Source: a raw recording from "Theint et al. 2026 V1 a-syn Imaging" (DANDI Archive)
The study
Thy1-jRGECO1a mice were injected in primary visual cortex (V1) with alpha-synuclein pre-formed fibrils, which seed aggregates, or a control solution, then imaged awake through a cranial window over the following months. It asks how cortical alpha-synuclein pathology affects spontaneous and visually evoked activity.

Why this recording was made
It is one of many, taken here 3 months after injection in upper-layer V1 of an awake, head-fixed mouse; the file does not give the injection group. Two-photon imaging shows jRGECO1a, a red calcium indicator that brightens when neurons and their processes fire; it does not report aggregates. Left: fluorescence. Right: the same field as dF/F over each pixel's 30th percentile, 0% black to +75% white; faint flickering grain is photon noise. By protocol, gratings in one of 8 directions appeared for 1 s with 3 s of gray between; onsets and directions are not in the file. The clip is an excerpt, 0 to 59.6 s, 150 frames, each averaging 4 raw 10 Hz frames (0.4 s), so fast events blur. Frames are aligned sideways; depth motion and bleaching are uncorrected. Pixels 1.1 µm.

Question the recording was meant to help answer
Which neurons change their fluorescence during grating viewing, when, and how strongly?

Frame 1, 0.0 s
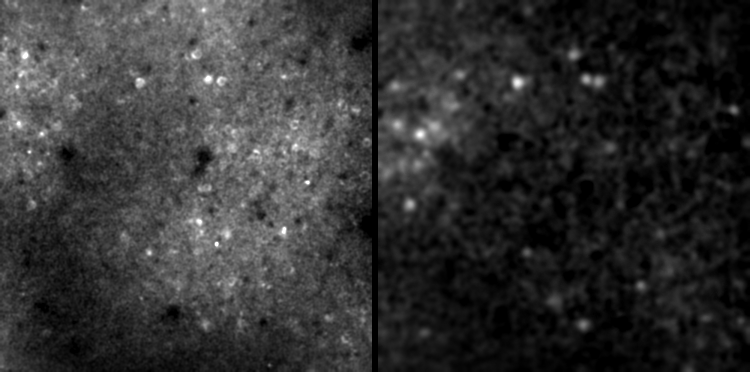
This is upper-layer V1 in an awake mouse, where Thy1-driven jRGECO1a labels mainly excitatory pyramidal neurons. Spikes open voltage-gated calcium channels, and calcium binding brightens the indicator within tens of milliseconds. Clearance is fast: in V1 of Thy1-jRGECO1a mice half of the signal is gone about 0.11 to 0.18 s after the last response peak, so most of it can vanish within one 0.4 s frame [PMC6181368]. Some cell bodies appear as rings because a nuclear export signal keeps the indicator out of the nucleus. Between them lies neuropil, the unresolved mesh of dendrites and axons, while the larger dark gaps are probably blood vessels, which carry no indicator.

In mouse V1, neurons prefer particular grating directions and are largely intermingled rather than grouped into columns, so successive gratings should recruit different, scattered subsets. Running and arousal also change their gain. The study asks whether seeded alpha-synuclein alters this activity, but one mouse of unknown group cannot answer that.

At the start, activity is sparse and uneven. One patch of several somata and their surrounding neuropil toward the left edge is above baseline, as are a single soma and a neighbouring pair. Several of the brightest compact spots in the fluorescence show little dF/F. jRGECO1a is known to accumulate in lysosomes and respond less there [PMC4846379], so these are probably indicator deposits rather than firing neurons. Whether a grating is on is unknown.

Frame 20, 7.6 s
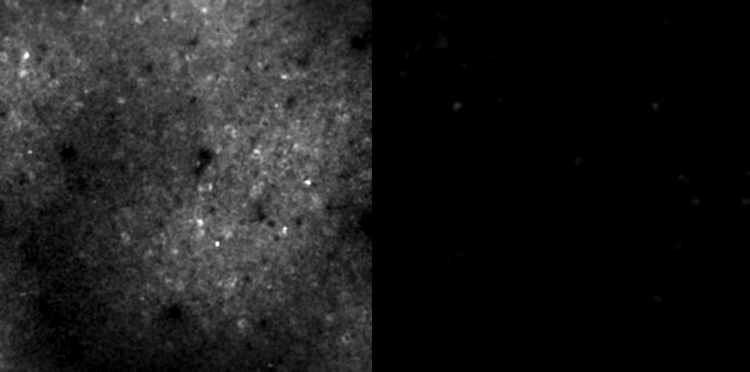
The early assembly falls silent, flickers back once, and otherwise gives way to small, shifting sets of neurons, between moments when the whole field is quiet. The starting patch, somata and neuropil together, is gone by 1.2 s, so its cells probably stopped firing together and cleared their calcium. A different soma near the field's upper edge then fires strongly at 2.4 s and is back near baseline by 4.0 s. At 4.4 to 4.8 s the left patch and several of the somata that opened the clip light again, more weakly, about 4.4 s after the start, which suggests a shared input returning. At 6.4 to 6.8 s the upper-edge soma fires again almost as strongly as before, alongside the single soma lit at the start and a few neighbours; these too have faded by 7.6 s. Both repeats are close to the 4 s grating cycle, but one repeat each could be chance or spontaneous firing.

Diffuse dF/F falls across the field at 4.0, 5.2 and 7.6 s, perhaps from a shared drop in neuropil activity, though depth motion could do the same. Several compact spots stay bright through these lulls, supporting the idea that they are indicator-rich rather than firing.

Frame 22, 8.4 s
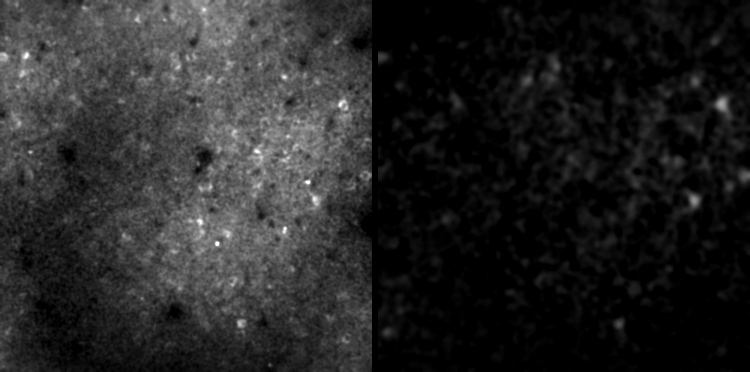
A new, scattered set of neurons fires together as the field comes out of its lull. By 8.0 s, three widely spaced somata stand well above their surroundings: two on the right and one near the lower edge. Only the lower of the right-hand pair was faintly active at 7.6 s. The two on the right stay bright at 8.4 s, so they probably kept spiking or still hold calcium from a burst, while the lower-edge cell has already dimmed. A soma at the right edge and weaker ones elsewhere are clearer by 8.4 s.

Diffuse dF/F jumps across the field at 8.0 s and partly subsides by 8.4 s, which fits a brief shared input to neuropil, from a grating or arousal, or recovery from a depth shift. Cells standing out above it favour real firing, though refocusing could contribute. This burst comes only 1.6 s after the 6.4 s activity, so, with gratings 4 s apart, both cannot be equally prompt onset responses.

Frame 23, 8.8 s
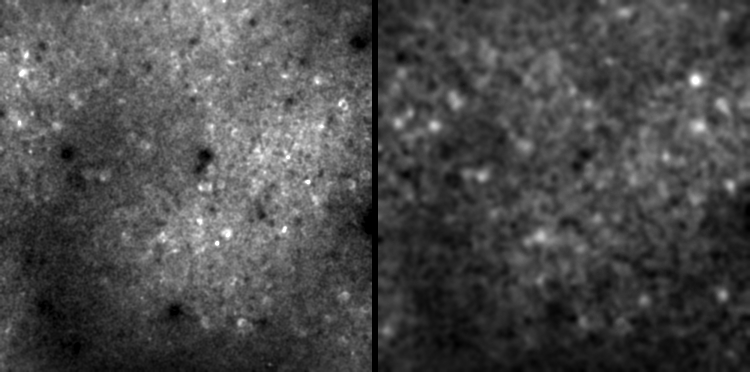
A widespread rise now sweeps the field, joining new neurons to those already firing. Neuropil dF/F climbs almost everywhere within 0.4 s, more strongly in the upper half than the lower. The two right-hand cells from 8.0 s hold most of their signal but stand out less as the neuropil rises around them. A faint neighbour becomes the brightest cell in the field, and others appear below it, on the left, left of the lower centre and at lower right.

Shared visual or arousal-linked input could do this. The fine texture of the tissue also changes slightly, most in the upper left, so a small movement may add to the brightening; running or a postural shift could both raise cortical activity and move the brain. The lower-edge soma's change from filled to ring-shaped needs no such movement: its calcium signal has fallen by about half since 8.0 s, and a cell with less cytoplasmic glow shows its dark nucleus more clearly. The brightest new somata probably are firing.

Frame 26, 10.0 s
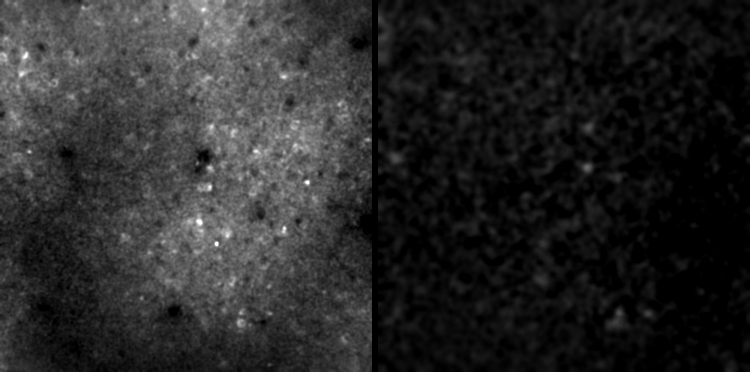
The widespread rise collapses almost as abruptly as it came, and V1 returns to a quiet state. Neuropil dF/F drops nearly everywhere by 9.2 s. The brightest soma loses about two thirds of its signal in that single 0.4 s step, which is what fast clearance of jRGECO1a allows once spiking stops; it does not require the cell to have left focus.

Not everything follows the field. One soma near the right edge fades more slowly and stays visible through 9.6 s, so it probably kept firing. The lower-edge soma rebounds to its 8.0 s level at 9.2 and 9.6 s while its surroundings dim, then falls steeply by 10.0 s, as expected from a second burst of spikes. It looks filled while bright and ring-like when dim, consistent with calcium changing in the cytoplasm around the nucleus. A small group beside the central vessel is faintly active at 9.6 s.

By 10.0 s only a few weak spots remain, and the right side is darkest. No grating response can be assigned.

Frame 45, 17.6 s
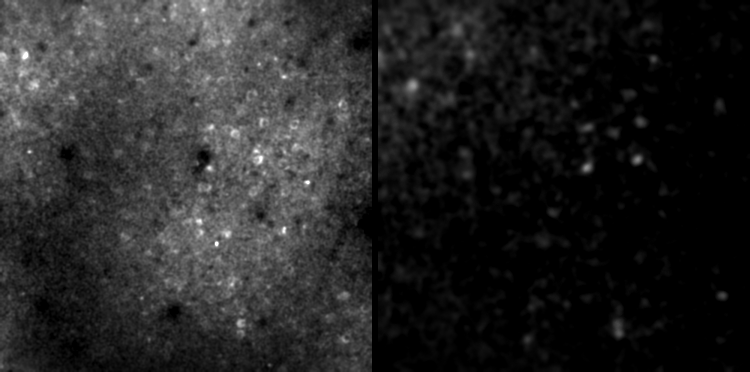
V1 switches back on strongly by 11.2 s, then quietens as activity passes to different, smaller sets of neurons. At 11.2 s many scattered somata stand well above a raised neuropil, as expected from intermingled cells sharing visual or arousal-linked input. The lower-edge soma is the brightest; it stays lit through 12.0 s, so it probably kept spiking, and has fallen back by 12.4 s. By 12.4 s another set, near the upper edge and beside the central vessel, has replaced most of the first.

From 13.6 s activity is sparser. One upper soma is lit at both 13.6 and 15.2 s, a left-edge cell flares at 15.2 s, and the upper-edge soma fires again near 11.2 and 14.4 s, its third and fourth repeats at roughly 4 s spacing. A ring-shaped soma at the right edge, faint at 8.4 s, brightens at 12.4 s and strongly at 16.4 to 16.8 s. Four-second repeats in two separate cells, at different points of the cycle, make some locking to the gratings likely.

Neuropil dF/F vanishes on the left at 16.4 s, then partly returns there at 17.6 s while the right stays dark. Local input or a slight tilt could cause this lopsided change.

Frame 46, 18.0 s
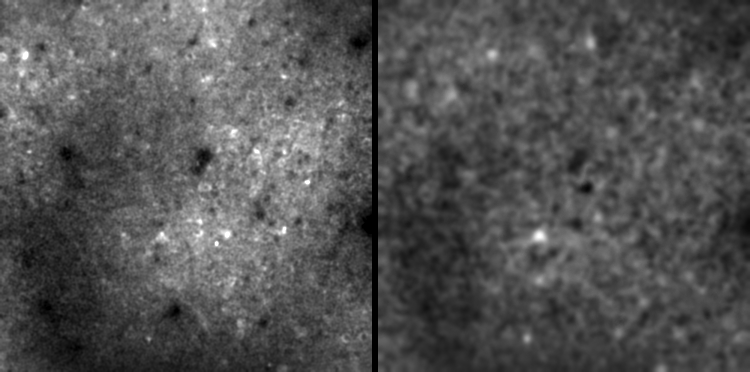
Calcium or background signal rises across nearly the whole field in 0.4 s, the largest such surge so far. Mean fluorescence jumps by about a quarter, and neuropil dF/F goes from near zero to clearly positive almost everywhere. The fine texture of the tissue is as similar to its usual pattern as in quiet frames, and vessel profiles keep their size, so a depth shift is not evident here. Widespread neuropil input, from the grating or from arousal, is a better candidate, though a shared change in collected light could add to so even a rise.

A soma just below the central vessel looks dark only because its surroundings brighten; it was already low at 17.6 s and does not join in. The two brightest somata of 17.6 s fade within one step, which the indicator's fast clearance allows.

One cell left of the lower centre appears abruptly, filled and roughly triangular, about 80% above baseline. The same cell flashed in the 8.8 s surge, so it is probably a pyramidal neuron that fires when the field brightens. This surge follows that one by 9.2 s, which does not match the 4 s cycle, but weaker lifts near 2.4, 6.4, 10.4 and 14.4 s point to a grating-locked component arriving at about this point in the cycle.

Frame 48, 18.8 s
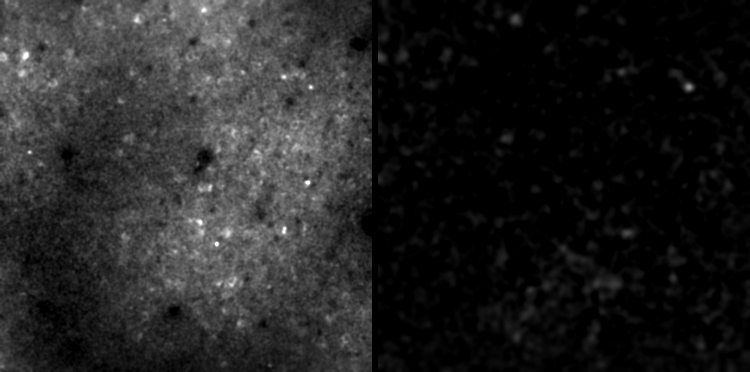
The widespread rise reverses within 0.8 s and the cortex falls quiet. Neuropil dF/F drops partway by 18.4 s and is near zero almost everywhere by 18.8 s, a fall that shared visual or arousal-linked input ending would produce. The triangular cell loses most of its excess in the first 0.4 s step, which matches jRGECO1a clearance in these mice, so a brief burst of spikes explains its flash well. The soma below the central vessel stands out less darkly simply because its surroundings dim. Tissue texture and vessel profiles stay as they were, so the brain need not have moved.

Little activity remains. A weak soma left of the central vessel persists through 18.4 and 18.8 s, and the upper-edge soma is weakly lit at the same time, again 4 s after its last firing. Faint signal lingers in the lower-centre neuropil, perhaps modest firing. A compact upper-right spot, faint at 18.4 s, is brightest at 18.8 s, too briefly to interpret.

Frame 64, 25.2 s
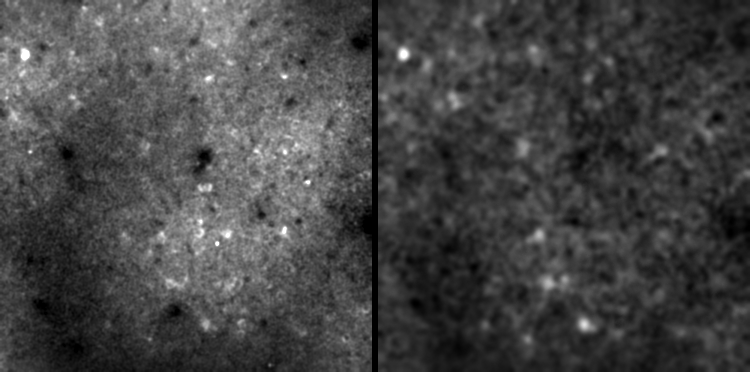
V1 wakes from its lull with a convincing burst of firing, then hands activity between small sets of neurons. At 20.0 s the lower-edge soma, right of the lower vessel, fires over quiet neuropil as the right-edge ring soma begins to brighten. By 20.8 s that soma and a second one lower on the right edge, a pair above the central vessel and a cell below and left of it stand well above a risen neuropil. The right-edge ring peaks at roughly +150% and stays bright through 21.6 s, far longer than the indicator's decay, so it kept spiking. Most have faded by 22.0 s while neuropil remains raised. At 23.2 s cells just below and left of the central vessel take over.

At 24.0 s the left falls silent, but the right-edge ring is active again. It has now lit near 8.4, 12.4, 16.4, 20.0 and 24.0 s, five cycles running, so its firing is probably tied to the grating sequence, although the onset and directions remain unknown.

By 25.2 s neuropil rises widely and an upper-left soma dominates, swelling from an already bright spot as its calcium climbs. The triangular cell flashes again, as it did in both earlier surges. Tissue texture and vessel profiles stay stable, so firing explains these cells better than depth movement.

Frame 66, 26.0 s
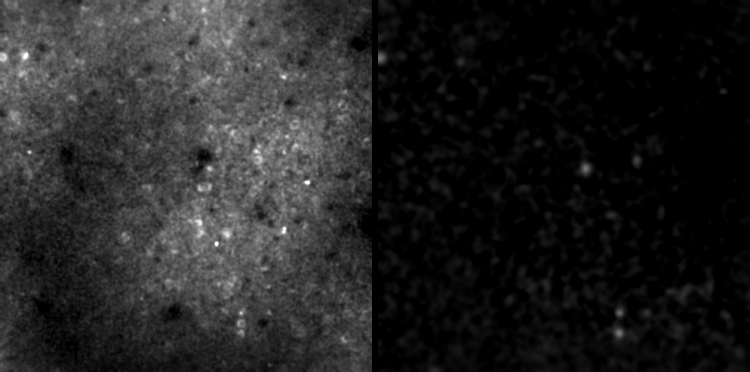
The third widespread surge collapses within 0.8 s and the cortex falls quiet. Neuropil dF/F drops steeply by 25.6 s and is near zero almost everywhere by 26.0 s, lingering faintly along the lower part. Rings on the right look crisper as the glow around them drops, and the tissue texture itself does not change. The upper-left soma dims over two frames rather than one, so it probably fired on for a while before its calcium cleared; its outline shrinks to the original compact spot as it fades.

Against this fall, a small spot beside the central vessel stands out at 25.6 and 26.0 s, as does a stacked pair of probable somata flanking the lower-edge soma at 26.0 s. Firing is plausible in both. The surges begin 9.2 and then 7.2 s apart, which fits arousal or other irregular input better than the 4 s grating cycle alone.

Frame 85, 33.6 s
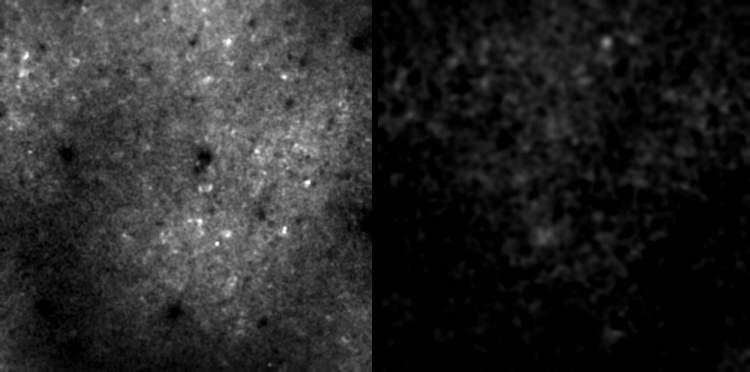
V1 cycles from sparse firing through one broader burst and back, recruiting largely different neurons each time. At 26.4 to 26.8 s a modest field-wide lift brings a top-edge soma and the upper-edge soma, which again fires 4 s after its last response. At 27.2 s a cell near the left edge and a compact bright spot on the right, lit for that frame only, stand out over quiet neuropil. By 28.4 s scattered somata on the right, at lower right and upper left are active above a modest neuropil rise. Vessel outlines hold steady and right-hand somata remain crisp rings, so shared visual or arousal-linked input explains this better than refocusing.

By 29.6 s most of that set has faded, as calcium clearance allows, while the right-edge ring soma is lit, having begun near 28.8 s, one more cycle after 24.0 s. Activity then favours upper cells at 31.2 s and other scattered cells, weakly, at 32.4 s.

At 33.6 s neuropil rises mainly in the upper field and left of lower centre. An upper soma seen at 31.2 s returns more strongly, probably firing again. The uneven rise could be local input; the tissue texture gives no sign of a depth shift.

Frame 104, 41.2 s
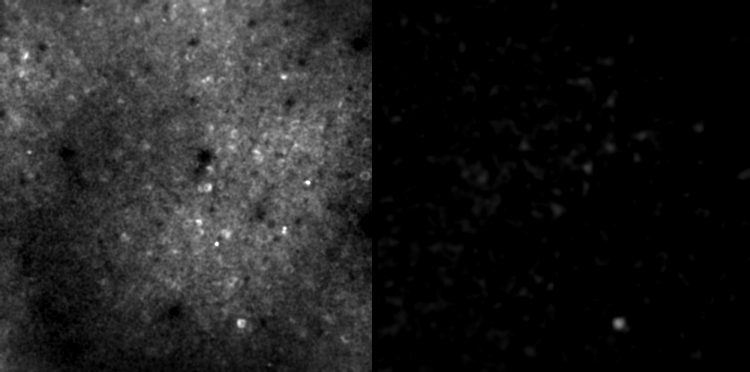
V1 falls to its quietest so far, rebuilds in modest bursts, then empties until one neuron fires nearly alone. The upper-field rise is gone by 34.8 s, leaving a weak soma left of the central vessel and a compact spot at the lower right edge. At 36.0 s the upper-left soma that dominated at 25.2 s flares again, and it stays above its surroundings to about 37.2 s while field dF/F sinks to zero around it. A cell that glows on through the deepest lull is almost certainly spiking.

At 37.6 to 38.0 s neuropil rises modestly, and somata around the central vessel, on the left and on the right stand above it. Vessels and right-hand rings stay sharp, which favours shared visual or arousal-linked input over refocusing. By 38.8 s most have dimmed and slight activity lies at lower right. A brief, somewhat larger lift at 39.2 s brings in the lower-edge soma and a left-edge cell; at 40.0 s almost nothing is active.

The lower-edge soma, a faint ring at 40.0 s, brightens again from 40.8 s and is strong at 41.2 s over dark neuropil, probably from a burst of spikes.

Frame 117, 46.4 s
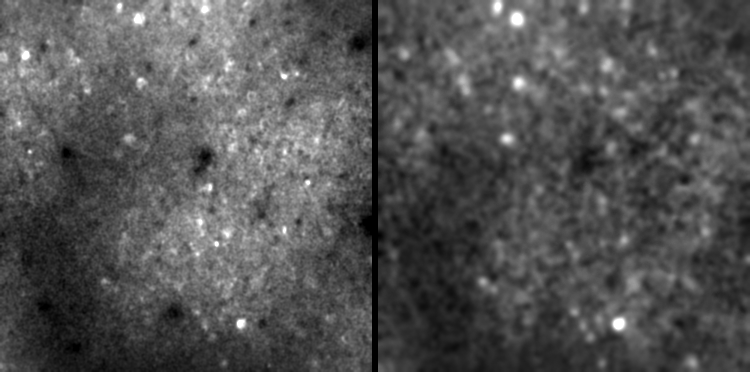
V1 rebuilds activity cell by cell, then a field-wide surge arrives in which several neurons probably fire hard. The lower-edge soma is near baseline by 42.0 s, as calcium clearance allows. At 42.4 s a brief lift brings the upper-edge soma and a cell below it. The upper-left soma starts weakly at 42.8 s, pauses, and stays strong from 44.0 to 45.6 s while neuropil falls back around it. That far outlasts the indicator's decay, so it kept spiking. A soma just below the central vessel is lit from 43.2 s and strongest at 44.0 s while its adjoining neighbour barely changes, a difference that favours calcium entry over refocusing; it fades by 44.8 s as other scattered cells take over.

By 46.4 s neuropil rises almost everywhere, and the lower-edge soma, two upper-edge somata and two cells left of the midline stand far above it. This comes 4 s after the 42.4 s lift, at the same point of the grating cycle as several earlier ones, so visual input probably contributes alongside arousal. The upper-left soma, by contrast, fades over these frames. The tissue texture has begun to change slowly since about 42 s, which suggests a gradual drift in depth rather than a jump with the surge.

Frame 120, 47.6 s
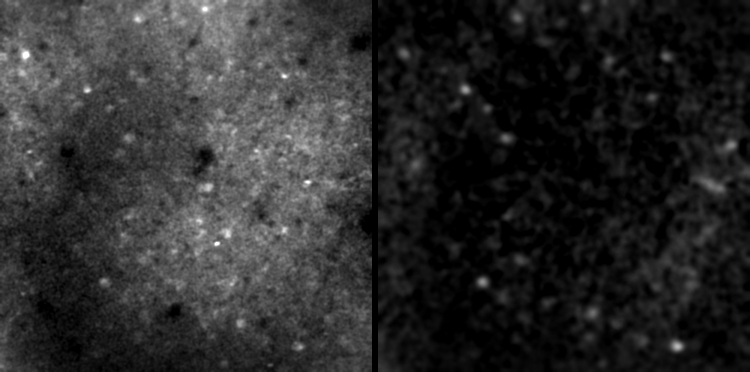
V1 winds down from the surge over about 1.2 s, and individual neurons fade at different rates, so firing stops at different times. The lower-edge soma stays strong at 46.8 and 47.2 s and is nearly gone by 47.6 s. The brightest upper-edge soma holds similarly and then fades, and the lower of the two cells left of the midline is still weakly lit at the end. jRGECO1a in these mice loses most of its signal within one 0.4 s frame, so cells that stay bright for two or three frames must have kept spiking.

Other cells join late: a lower-right soma and one at upper left brighten by 47.2 s and outlast the neuropil, fitting scattered firing. A cluster beside the central vessel shows for only one 0.4 s frame, which a few spikes could explain. Neuropil is near zero across most of the field by 47.6 s, with a faint streak, perhaps a process, near the right edge.

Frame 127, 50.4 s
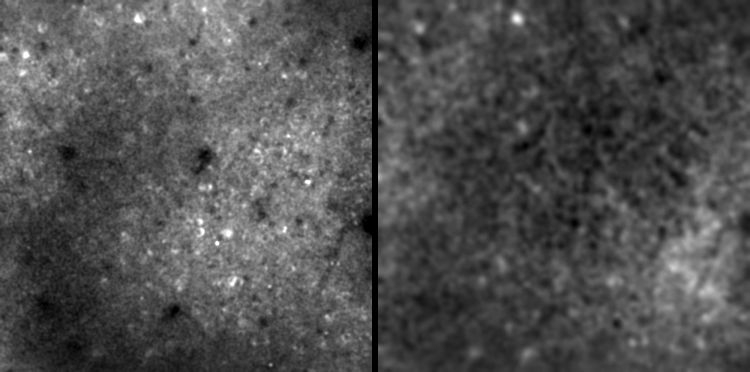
V1 fires sparsely, falls almost silent, then enters another field-wide surge. The upper-left soma restarts at 48.0 s and stays near the top of the scale through 49.2 s, even as neuropil around it drops, then weakens at 49.6 s and is nearly gone by 50.0 s. More than a second at this level means sustained spiking, not one burst decaying. An upper-edge soma and a crisp ring-shaped cell right of the central vessel flare at 48.4 s over dark neuropil and are still lit at 48.8 s, so firing is likely there too.

From about 48 s the neuropil at lower right and along the left edge stays raised relative to the rest, even in the quietest frames, while a thin branch of the right-edge vessel comes into view at lower right. The focal plane has probably drifted or tilted slowly, so this patch should not be read as local activity.

At 50.4 s neuropil dF/F jumps almost everywhere, most at lower right, while the upper-edge soma lights again. Lifts at 42.4, 46.4 and 50.4 s now fall exactly 4 s apart with the same soma in each, so part of this surge is probably grating-locked, with arousal or slight movement adding to it.

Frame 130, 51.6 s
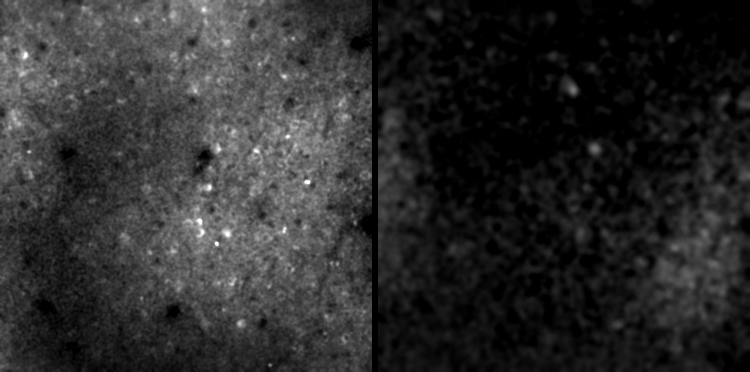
V1 leaves the surge in stages, and small sets of neurons briefly take over. Neuropil dF/F falls across most of the field by 50.8 s and is near zero over the upper field by 51.6 s. The lower-right neuropil still looks raised, but it was already so in the quiet frames before the surge, and the thin vessel branch there remains in view, so a slow change in focal plane explains this patch better than lingering local input. The upper-edge soma stays lit through 51.2 s and is lost by 51.6 s, so it probably went on spiking for most of a second.

At 51.2 s, three separate somata brighten: one right of the central vessel, one below it, and the lower-edge soma. The first remains at reduced strength at 51.6 s; the other two nearly vanish in one step, as fast clearance allows after a few spikes. An elongated upper-field spot appears last, too recently to interpret.

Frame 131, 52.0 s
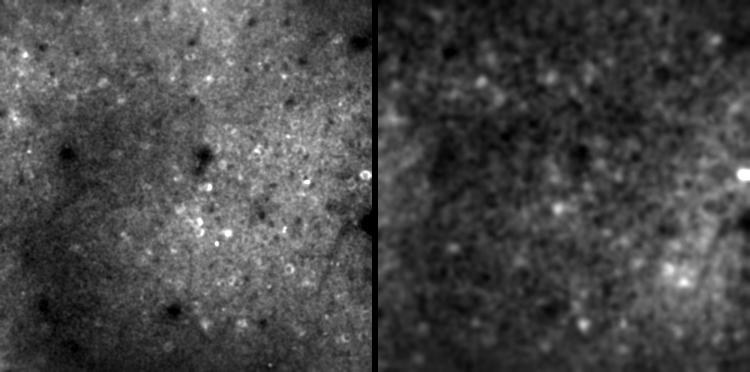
V1 enters another field-wide surge, in which a few neurons fire strongly. Neuropil dF/F rises almost everywhere within 0.4 s, most at lower right and near the right edge, where the baseline was already raised. The right-edge ring soma goes from inconspicuous to the top of the dF/F scale, far above its surroundings. This is the same cell that lit near 16.4, 20.0 and 24.0 s, and 52.0 s falls on the same point of the 4 s cycle, so strong calcium entry is more likely than a chance of focus. A close pair at lower right, a cell below and left of the central vessel and one near the lower edge rise more modestly.

The soma right of the central vessel and the elongated upper spot lose their signal in this step, as clearance allows once spiking stops. This rise follows the 50.4 s surge by only 1.6 s, so both cannot be equally prompt grating-onset responses. They could be answers to different parts of the stimulus cycle, or this one could reflect running or arousal, which may also move the brain.

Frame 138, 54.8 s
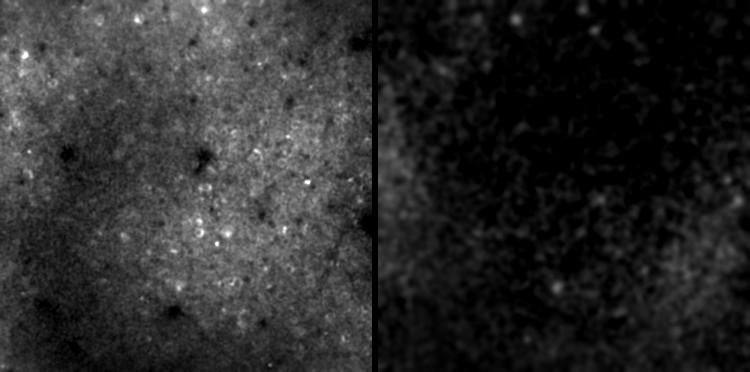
V1 climbs to the peak of the surge, then drains within about 1.2 s, leaving a few neurons to fire over a weaker second rise. At 52.4 s neuropil rises further almost everywhere, and an upper-field soma left of the midline, a soma near the lower edge and the lower-right pair stand far above it. That lower soma lies between the lower vessel and the lower-edge soma of earlier bursts, which hardly takes part here. It and the upper-field cell stay strong at 52.8 s, favouring real calcium entry. The saturated right-edge soma is still bright at 52.4 s and falls to its surroundings by 52.8 s, a drop that fast clearance allows.

By 53.6 s mainly the lower-right and left-edge neuropil remain raised, as they have since about 48 s. A soma near the upper right edge flares at 53.2 s and again at 54.0 s. At 54.4 s neuropil lifts, while the upper-edge soma and one just above the lower vessel brighten; both remain lit at 54.8 s as neuropil collapses. This is the fourth such lift in a row at 4 s spacing, after 42.4, 46.4 and 50.4 s, with the upper-edge soma in each, which makes a grating-locked response likely despite the larger surge in between.

